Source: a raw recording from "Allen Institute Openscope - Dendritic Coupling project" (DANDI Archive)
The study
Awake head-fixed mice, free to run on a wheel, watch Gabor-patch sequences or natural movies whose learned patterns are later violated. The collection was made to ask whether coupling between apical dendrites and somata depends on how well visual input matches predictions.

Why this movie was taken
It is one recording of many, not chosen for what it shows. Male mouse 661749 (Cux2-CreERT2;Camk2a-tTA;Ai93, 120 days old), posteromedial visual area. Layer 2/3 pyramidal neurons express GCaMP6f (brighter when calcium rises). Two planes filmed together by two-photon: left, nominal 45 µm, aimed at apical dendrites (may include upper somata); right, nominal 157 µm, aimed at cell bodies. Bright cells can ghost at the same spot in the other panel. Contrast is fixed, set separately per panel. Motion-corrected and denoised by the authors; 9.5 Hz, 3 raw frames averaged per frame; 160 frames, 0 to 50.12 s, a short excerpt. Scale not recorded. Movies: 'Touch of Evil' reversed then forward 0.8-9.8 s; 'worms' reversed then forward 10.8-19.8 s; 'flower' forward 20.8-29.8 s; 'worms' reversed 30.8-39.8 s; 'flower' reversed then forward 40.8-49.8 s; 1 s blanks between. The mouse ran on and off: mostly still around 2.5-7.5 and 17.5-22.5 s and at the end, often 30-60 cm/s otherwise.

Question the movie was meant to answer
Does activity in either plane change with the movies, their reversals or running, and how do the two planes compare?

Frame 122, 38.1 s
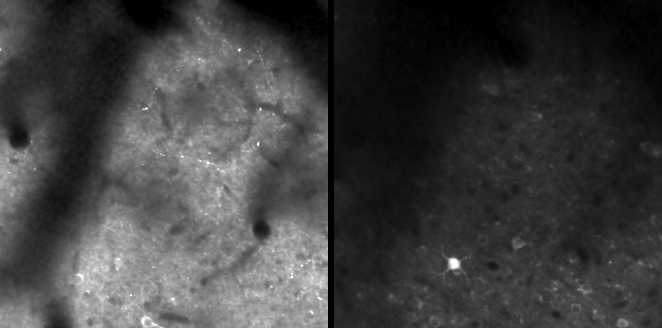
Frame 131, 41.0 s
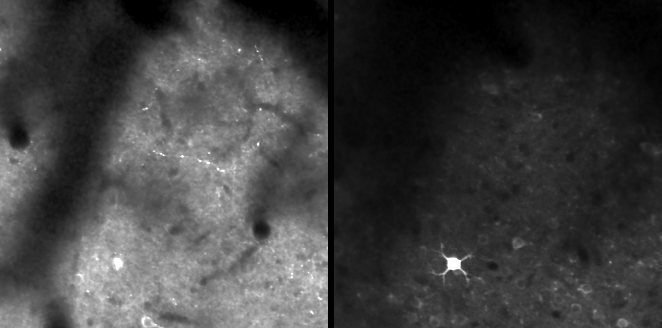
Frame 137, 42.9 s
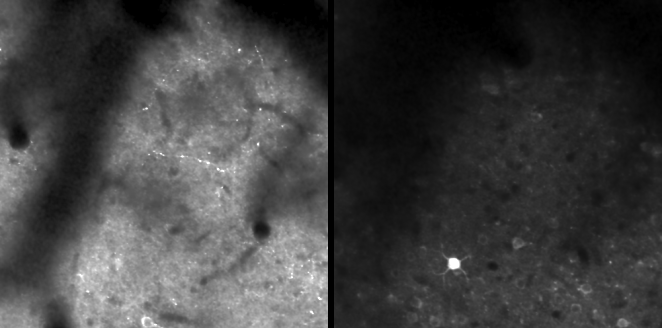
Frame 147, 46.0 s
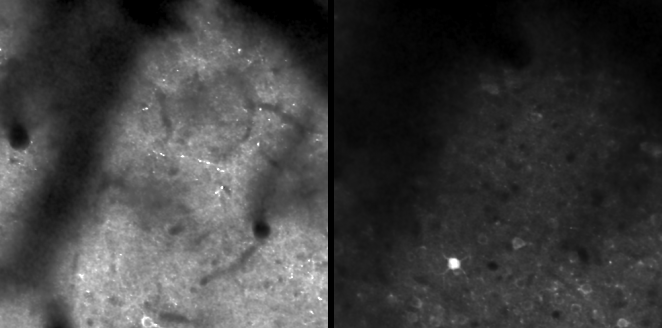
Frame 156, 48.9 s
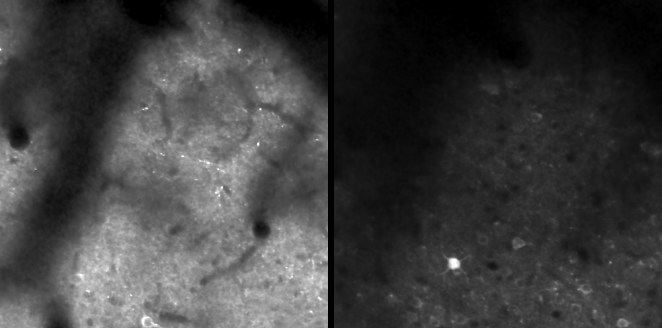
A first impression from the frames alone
A single beaded fibre holds high calcium for over ten seconds, across a film change, a blank and a deep burst. Seen: the puncta rise steeply from about 37.5 s, are fully lit by about 38.5-40 s, stay lit through the 39.8-40.8 s blank, the film start and the filled cell's burst, and dim only from about 47 s, with some still visible at 50.1 s. The same fibre was already lit at 0 s and faded over several seconds. Known: GCaMP6f decays in under a second after brief firing, and denoising here adds only about 3 s. Inference: regularly spaced varicosities suggest an axon, so this may be persistent firing of one labelled cell or sustained presynaptic calcium, on a time scale that matches neither the films nor any deep soma. Unhealthy calcium handling is the dull alternative.

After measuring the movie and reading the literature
Beaded fibre near surface glows ten seconds
In one recording of one mouse, a thin beaded nerve fibre near the brain surface, probably an axon, stayed bright for roughly nine to ten seconds, most likely from repeated or continued activity, although the noise removal used on the recording blurs time and could have joined separate bursts.

Tests that could not be run come first: undenoised frames for the true duration, a structural stack to tell axon from dendrite, a real z-shift control, and the rest of the session for recurrence. The claim is therefore about one fibre and one bout, in 1 of 6 movies.

A thin row of beads runs almost 100 pixels across the shallow plane. Seven of seven measured beads cross half-height between 37.5 and 38.5 s, and the row stays visibly lit through the end of one film, the blank and the start of the next. Several beads are clipped by the display. On unclipped pixels the mean is above half-maximum for 9.4 s, declines to 67%, has a second hump at 45.4 s and then falls; 6 of 7 beads last at least 8 s but only 2 of 7 at least 10 s. At 0 s, 5 of 7 beads were partly lit (14-49% of the later peak) and the two left ones were not.

An image shift is unlikely. Residual motion is at most 0.05 pixel, 80 steady puncta did not change, whereas simulated blur of half a pixel would have shown, and none of the 80 rose as much as the least-changed bead. A small tilt remains possible: a second bead cluster near the right edge rises at the same moment, though it may be another branch of the same axon.

Could processing have made it? Denoising could lengthen it and join separate bursts. Three-frame averaging (about 0.3 s) is too short to matter, and the excerpt cuts off both the earlier dimming at 0 s and the end of the bout. Blur depends on brightness: dim puncta here last a median of 6.3 s, bright ones 3.5 s, with 16 of 35 under 3 s. Under an assumed 6.3 s kernel two or three brief events explain 81-91% of the trace; under 3.1 s five are needed; one never suffices. So activity at more than one moment is well supported, while continuous firing is only possible. Against anything special, 2 of 35 other bright puncta in the clip also last at least 9 s.

The beads suggest an axon, inferred from shape alone. No parent cell could be named, and the filled deep cell is unlikely since its 31 s burst left the fibre dark. Cause and mechanism are untested.

No paper is linked to the dataset, and passages read in sister papers do not report this. Bouton calcium in axons is well known; barrage firing shares the time scale but is described for inhibitory cells only. What is left as new is one long unstimulated bout in one presumed axon, of modest interest.

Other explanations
Within the best explanation: (a) a few separate bursts joined by blur, about 40%. For: two humps, 5-7 s duration mode for dim puncta. Against: 16 of 35 bright puncta in the clip last under 3 s. (b) continuous firing or sustained presynaptic calcium, about 35%. For: 9.4 s on unclipped pixels, above the 90th percentile (7.6 s) of equally bright puncta. Against: humps, early drop of the left end, 2 of 35 other bright puncta are just as long.

Outside it: (c) focus shift or tilt revealing the fibre, about 10%. For: thin structure; a second bead cluster near the right edge (y 134-155, x 309-319) rises at the same time (r 0.86-0.94 over the last 60 frames); left and right ends fade differently. Against: 0 of 80 steady puncta changed comparably. The blur simulation is only a stand-in for a z shift. No consistent relation to running: off at 46-57 cm/s from 22.5 to 35 s, mostly on at 30-52 cm/s after 37.5 s (caption). (d) Unhealthy calcium handling, about 10%. For: a brightly filled cell lies in the deep plane. Against: dark for over 20 s, steep rise, later fall. (e) Other, about 5%.

Separate question, identity: thin dendrite instead of axon about 15%, not excluded. Axon of the filled deep cell about 5%: no response at its 31 s burst, and fibre onset precedes its 41 s burst by about 2 s.

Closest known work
Nearest: PMC6664352 (opened, passages), a review: bouton calcium exceeds that of flanking axon, one spike decays in about 60 ms, boutons of one neuron differ more than 10-fold for one spike. Same: bead row with unequal beads. Differs: evoked short events with known drive. Left as new: only one unstimulated 8-10 s bout in one presumed axon.
PMC3952511 (opened, passages): barrage firing lasting on average 36 s (neurogliaform) and 10 s (fast-spiking), apparently starting in distal axons. Same: time scale. Differs: stated to be restricted to inhibitory interneurons and to need hundreds of evoked spikes; this line targets pyramidal cells.
PMC10860604, PMC10192216 (opened, passages): related OpenScope dendrite and soma imaging; no axon activity found in what was read.
PMC5792425 (opened, passages): axonal bouton structure in mouse visual cortex, not bouton calcium.
PMC5604087 (abstract only): epileptiform events in GCaMP6 lines including Ai93; very large events, unlike one fibre.
PMC6974354 (abstract only): tuft-wide transients in V1 layer 5 dendrites.

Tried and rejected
Parent cell: the best deep pixel reaches r 0.91, but shifted fibre traces give similar counts (19 peaks above 0.75 at true time vs 9-24 shifted; 5 above 0.85 vs 0-3), so none is named; deep spot (229,193) correlates 0.77 in the first 110 frames and rises slowly at about 38-43 s, a weak lead. Outside the fibre in the shallow plane 3 puncta exceed r 0.9 against 0-2 for shifts, so the right-edge cluster is suggestive only. Its cells' earlier correlation with the fibre is poor (r -0.01 to 0.53 in the first 110 frames). Fibre beads themselves correlate poorly before onset: mean pairwise r 0.12 among the 19 loosely chosen peaks, which include non-fibre spots. Propagation: a half-rise spread of 1 s is within the blur, not claimed. Other brief puncta lie beside the fibre (for example y 169, x 179, 1.6 s). A DeepInterpolation paper was sought to learn the denoising window and is not in the open collection; the method and window are therefore not confirmed. My earlier statement that bright puncta in this clip generally last 5-7 s was too broad: that holds for dim puncta.

